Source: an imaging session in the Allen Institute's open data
# A motor cortex neuron earns water with bursts it already shared with other cells

For eighteen minutes, one neuron in a mouse's motor cortex controlled a water spout. The task asked for that cell alone, but the cortex answered with a group. Thirteen of the 21 other cells under watch became more active as the spout approached, largely the same cells that had burst with the chosen neuron before the task began. The group's activity became more frequent, kept its shape, and then faded for two minutes near the end, taking the rewards with it.

The session held two further surprises. Much of what looked like learning, and much of what looked like a response to reward, can be explained by focus shifts of about two micrometres or less. And when cells were later stimulated with light, a few of them stayed full of calcium for a hundred times longer than usual.

## The circuit and the experiment

Layer 2/3 of motor cortex is a network of excitatory neurons that contact one another, share inhibitory neighbours, and receive input from the thalamus and from other cortical areas. A brain-computer interface tests how finely an animal can steer this network, because the experimenter decides which cell matters. In the published form of this task, mice raise the activity of that "conditioned neuron" within tens of trials, and few other cells change as much (Daie and colleagues, 2026, bioRxiv preprint).

Here a two-photon microscope imaged primary motor cortex at a nominal depth of 100 µm, near the top of layer 2/3, in a six-month-old female mouse. Her glutamatergic (Slc17a6) lineage carried a calcium indicator and the light-gated channel ChRmine. She had also received a virus carrying a second indicator that labels neurons of any type, so the cells are probably, but not certainly, excitatory. Brightness reports calcium, an indirect measure of firing. Percentages of brightness are relative to a cell's baseline.

Twenty-two hand-picked cells, two of which probably overlap in the image, were followed for 3.6 minutes before the task and then through 110 trials. On each trial the spout withdrew and a tone sounded. Whenever the conditioned neuron's brightness exceeded a fixed threshold, the spout stepped closer, and 6 mm of travel within ten seconds made water available. The experimenter cut the gain, the spout speed bought by a given brightness, by nearly half at about trial 16 and by a further 38% at about trial 93. The mouse earned 92 rewards, including nine in the first ten trials. Her earlier training is unknown.

The conditioned neuron was clearly in control. Its brightness predicted the time the spout took to arrive almost perfectly (correlation r = 0.99), with the spout lagging the cell by about a third of a second. It worked in bursts: on a typical rewarded trial, three quarters of the steps came in the last second.

## The rewarded pattern existed before the task

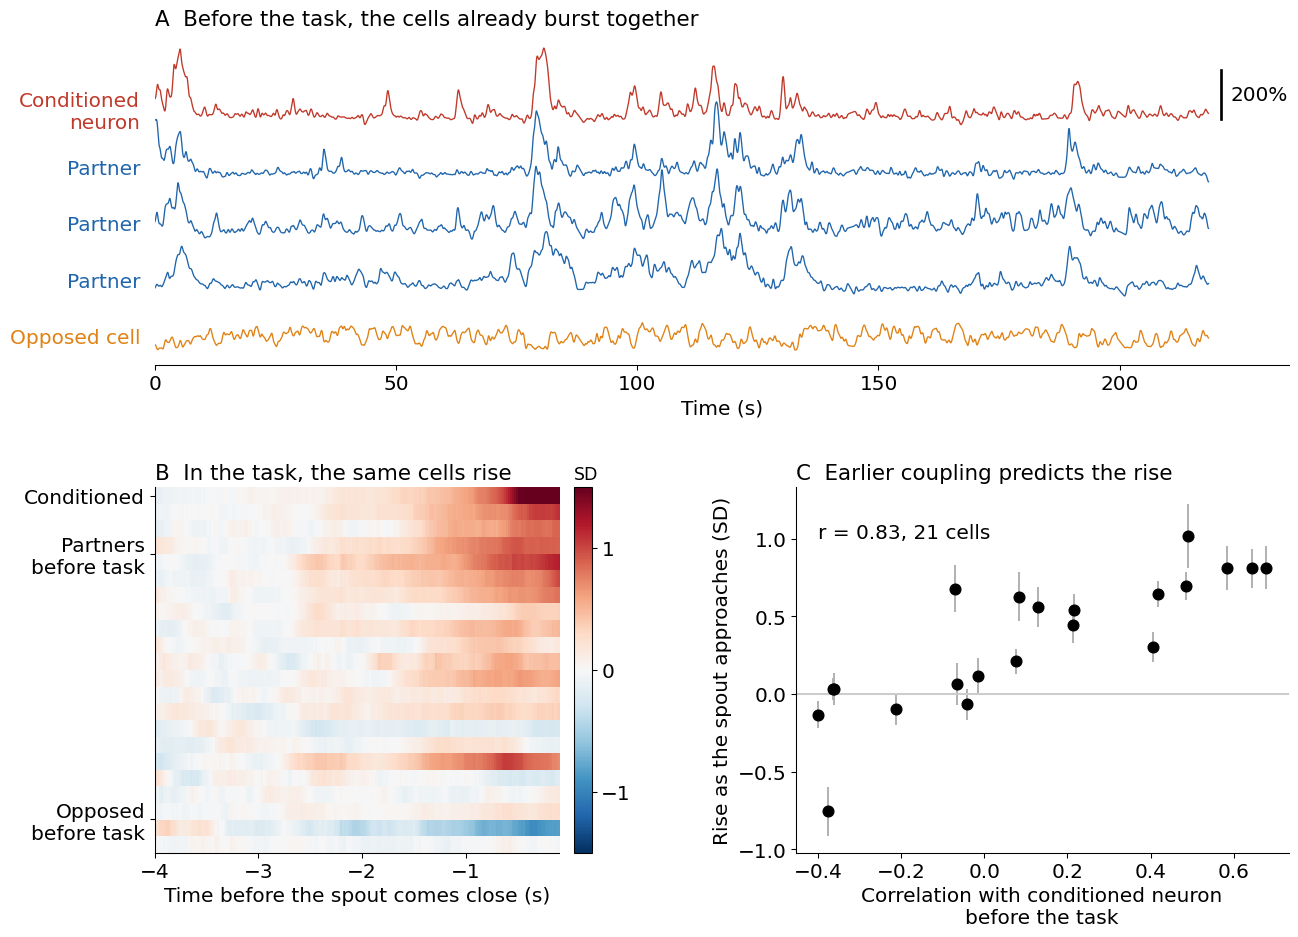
Before the task, the conditioned neuron fired occasional large bursts, and several other cells burst with it, mainly in about six episodes (panel A). Its three closest partners had correlations with it of 0.58 to 0.68. Four cells tended to do the opposite, with correlations of −0.36 to −0.40.

This arrangement carried over into the task. In the second before the spout came close, the conditioned neuron brightened by 50% of baseline compared with the earlier part of the trial. Thirteen other cells brightened significantly, by 4 to 38%, and one dimmed. Panel B shows all 22 cells, ordered by their coupling to the conditioned neuron before the task. That earlier coupling predicted how strongly each cell joined in (r = 0.83; panel C, in units of each cell's standard deviation).

The resemblance extended to the whole sample. Pairs of cells that fluctuated together before the task did so during it (r = 0.75 across 231 pairs, where shuffled cell identities rarely exceeded 0.15). A glow common to all cells is an unlikely explanation, since the match was still 0.73 without the shared signal.

The conditioned neuron was not simply a copy of the group. Its coupling to its closest partners was weaker in the task, at 0.33 to 0.44, and its old relationships with the other cells accounted for only about a fifth of its variance there. One cell also broke the rule. It was unrelated to the conditioned neuron beforehand (−0.07), yet rose strongly during the approach, and its coupling grew from 0.08 to 0.33 between the early and late trials.

Work in monkeys, reviewed by Daie and colleagues, finds that rapid interface learning largely preserves existing correlations, and this group behaved in the same way. A reasonable guess is that it shares an input tied to a movement or a surge of arousal that the mouse can repeat. Before the task, the brain shifted in depth by up to about 1 µm around the group's bursts (r = 0.55), which fits that guess and is far too little to have produced them optically. No measure of limbs, whiskers or pupil was available.

## Bursts became more frequent, but were not timed to the tone

The conditioned neuron produced 4.4 bursts a minute before the task and 7.6 a minute over the first 92 trials, counting peaks at least 60% above baseline. Their typical size hardly differed, at 130% before and 120% during. The rate was already 6.8 a minute in the first 15 trials. With only 16 earlier bursts for comparison the increase is borderline, and the cell's mean brightness was almost unchanged. The change was clearer in the cells that rose with it, whose joint bursts went from about two a minute to five.

The threshold sat just above the cell's usual brightness, so its earlier activity would have gone a long way unaided. At the starting gain, it would have delivered the spout in 86% of ten-second windows. At the middle gain it would have succeeded in 69%, against the 92% that the mouse achieved. A high success rate was therefore weak evidence of skill in this session.

Nor did the cell concentrate its activity after the tone. At the middle gain, real trials took a median of 4.1 seconds, and imaginary trials starting at arbitrary moments in the same activity would have taken 4.0. This comparison somewhat handicaps real trials, which began only once the cell had gone quiet, and often during the optical dimming described below. Still, the simplest reading is that engagement made a familiar burst more probable, and the spout moved whenever one came.

## Optics imitated both inhibition and learning

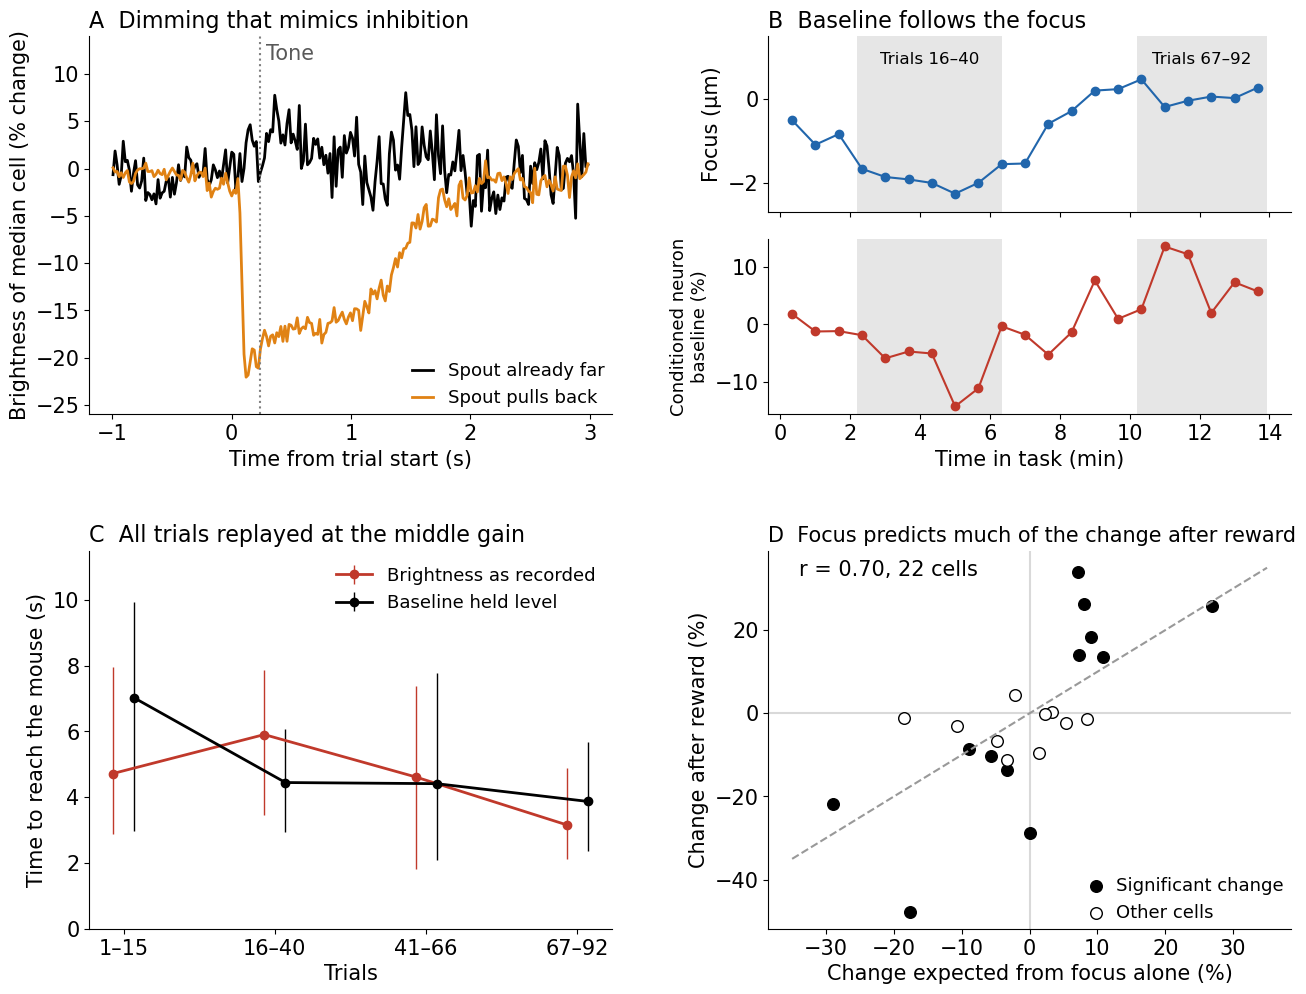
At the start of most trials the cells appeared to be sharply inhibited. The median cell dimmed by 21% within about a tenth of a second (panel A). But the dimming began before the tone, just as the spout pulled away, and it was absent on the 17 trials when the spout was already far off. With the spout close, the image sat roughly 10 µm to one side, and the microscope needed one to two seconds to catch up with each shift. The approach, after-reward and correlation results leave out those moments; the burst counts do not. On the 17 undisturbed trials, most of them late in the session, no cell responded significantly to the tone.

A slower optical change reached into the task itself. At constant gain, the median time to bring the spout in fell from 5.9 seconds in trials 16 to 40 to 3.1 seconds in trials 67 to 92 (p = 0.02). The experimenter noted "some learning". However, the focus had sagged during the slow block and moved back by about 2 µm near the eighth minute. The conditioned neuron's baseline brightness tracked it (r about 0.8; panel B), rising by 15% between the blocks. The threshold was fixed, so a brighter cell needed less firing to cross it.

With the baseline held level, the same activity would have given 4.3 and 3.8 seconds, a difference well within chance (p = 0.3; panel C shows medians and the middle half of trials). Bursts were no more frequent in the later block, at 7.2 a minute against 8.2.

Two trends point towards learning, though neither is significant. The median burst grew from 109% to 146%, and the very first trials would have been the slowest at equal gain and baseline. Part of the higher baseline could also be real, steady firing. The session thus allows a modest strengthening of the conditioned neuron but does not establish the selective increase reported across many sessions by Daie and colleagues.

## Two cells drop out once the water arrives

Cells that rose together during the approach seemed to part company afterwards. While the spout stayed at the mouth, six of the 22 were significantly brighter than during the wait and six were dimmer, in a pattern that held between earlier and later trials (r = 0.90).

Much of this division is probably optical too. With the spout close, the focus sat about 1.5 µm differently, and such a shift brightens some cells and dims others. Each cell's sensitivity to the slow drift predicted about half of the variation after reward (r = 0.70; panel D above), and the direction of all six increases. It did not predict the rise during the approach (r = 0.21).

Two cells stood out. Both rose during the approach and then fell below their waiting level, by 29% and 48% of baseline, at least 20 points further than focus would explain. They may lose their drive, or be inhibited, once the mouse drinks. Touch, tongue movement and reward cannot be separated here.

## For two minutes the bursts stopped

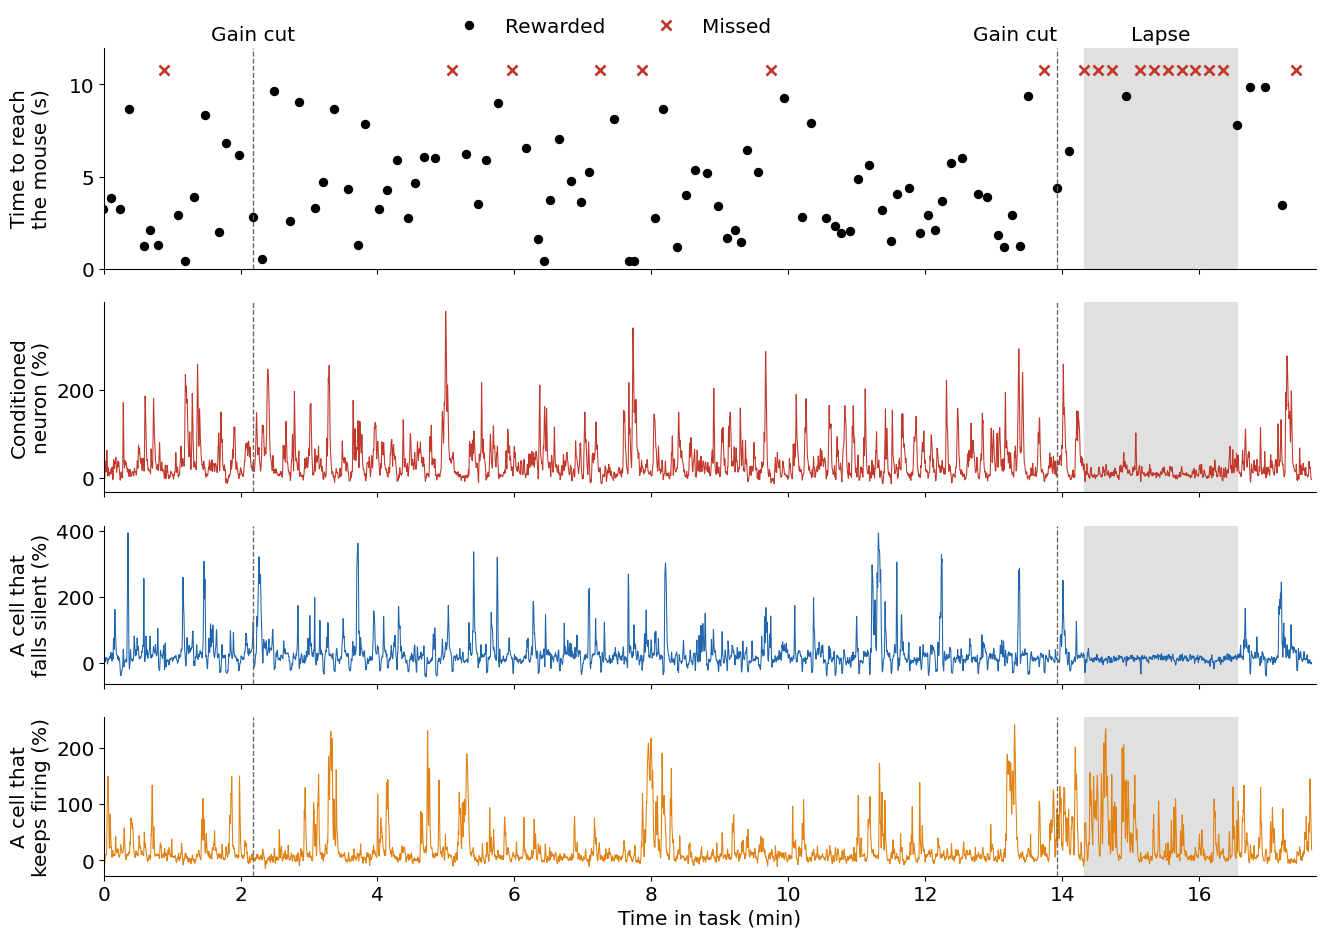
Two trials after the second gain cut, performance collapsed. The mouse missed 10 of 11 trials over 134 seconds, having succeeded on 25 of the 26 before the cut. The harder setting alone does not explain this. The conditioned neuron's activity in those 26 trials would have won 25 rewards even at the lowest gain, whereas its activity during the lapse would have won only 2 of 11 at the highest.

The cell had nearly stopped bursting. Its rate fell from 7.2 to about one a minute, below its rate before the task. While the spout was far away, the time it spent more than 50% above baseline fell from about 20% to 2%. The cells that usually rose with it quietened too, and their joint bursts all but vanished.

The cortex had not gone dark, and the focus had moved by only about 0.1 µm. Two cells outside the group were active for nearly twice as much of the time as in the preceding trials, although both had been similarly active at times earlier. Then the conditioned neuron's bursts returned, and four of the last five trials were rewarded.

A change in motivation is the most plausible cause. By then the mouse had drunk 87 rewards. She licked a median of 10 times per reward from the second cut onwards, against 15 earlier, and the two trials just before the cut had already been a slow success and a miss. She was not wholly unresponsive, since she licked within a tenth of a second when the spout did arrive in mid-lapse. Satiety and poorer returns may together have withdrawn the input that drives the group, but a single episode cannot separate the two.

## Light usually drove a brief, isolated response

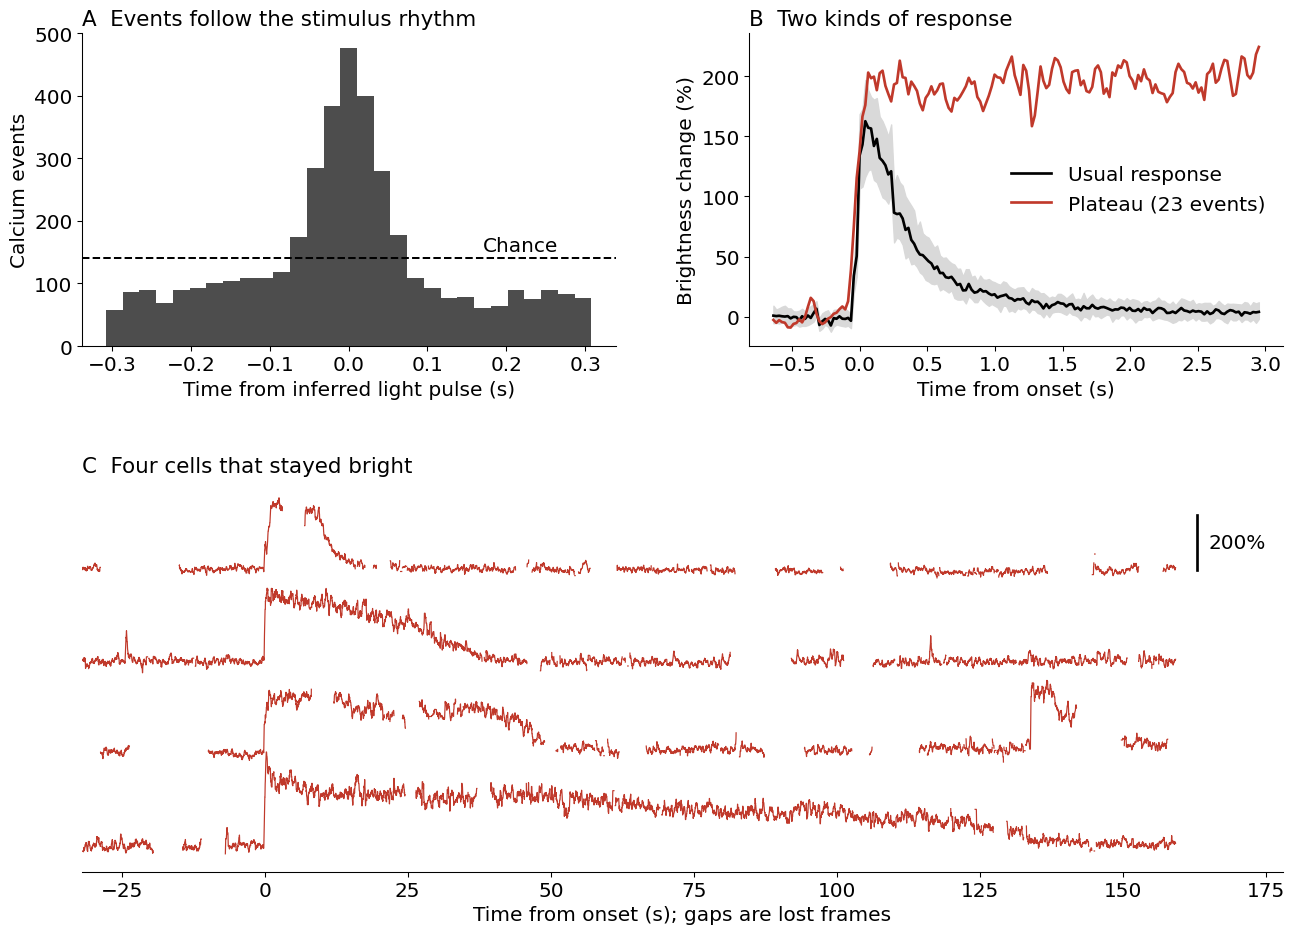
About twenty minutes after the task, a second laser delivered 3,585 stimuli, one every 0.63 seconds on average, to 240 target patterns, each listed as four points. A larger sample of about 200 separate cells was watched, which could not be matched to the 22 task cells. Stimulus times were not available and are inferred, for each cell, from the rhythm of responses in other cells.

Of some 4,100 abrupt calcium events, 53% fell within about 75 ms of an inferred pulse, where chance would give 24% (panel A). In all, 109 of 202 cells followed the rhythm significantly. Their typical detected response peaked about 160% above baseline and fell by half in 0.3 seconds (panel B). The other 93 cells may have had too little ChRmine, been poorly targeted, or been too dim to show a response.

Excitation did not spread widely. About half of the pulses were followed by a large event in exactly one cell, and a quarter by events in two or more. Whether a pulse fired a watched cell strongly or fired none, the average of the remaining cells differed by less than 0.5% of baseline.

This fits a circuit in which a few excitatory cells have weak effects on most others. In mouse barrel cortex, activating small groups is balanced by suppression of surrounding cells (Dalgleish and colleagues, 2020, eLife). But an average can hide strong links among a few partners, and Daie and colleagues found that correlated motor cortex cells tend to excite one another more. The target of each pulse is unknown here, so local connections remain a possible source of the group bursts.

## A few cells stayed on for half a minute

On at least 23 occasions, in 15 cells, calcium jumped and then failed to come down (panels B and C). These plateaus reached a median of 205% above baseline, not much higher than an ordinary response. But they took a median of 31 seconds to fall by half, about a hundred times longer. The shortest took 8 seconds and the longest several minutes.

The light very probably started them, since 20 of the 23 began within about 75 ms of a pulse, where five or six would be expected by chance. They were private to the affected cell. The median of the other cells moved by less than 1%, which argues against movement of the brain or a wave of activity across the network. Seven cells had more than one plateau, and some gave ordinary brief responses both before and after one.

The mechanism is a guess. Strong depolarisation could tip a neuron into self-sustained firing. Alternatively, the laser could briefly injure the membrane or release calcium from internal stores. Ultrafast laser pulses are known to set off calcium waves and oscillations in cultured cells with no light-gated channel (Day and colleagues, 2006, International Journal of Biomedical Imaging). The abrupt onset and smooth slow decline of many plateaus would fit a reversible injury, though only an electrical recording could decide. In either case, about 7% of these cells at some point carried the effect of one stimulus through a dozen or more of the stimuli that followed.

## What this session adds

In this one mouse, control of a single neuron rested largely on a pattern that the cortex already had. The clearest changes were in how often that pattern appeared: more when the task began, far less during the lapse. Whether practice also strengthened the cell remains open. The 22 cells were chosen by hand, so their proportions describe this sample and should not be read as a census of motor cortex.

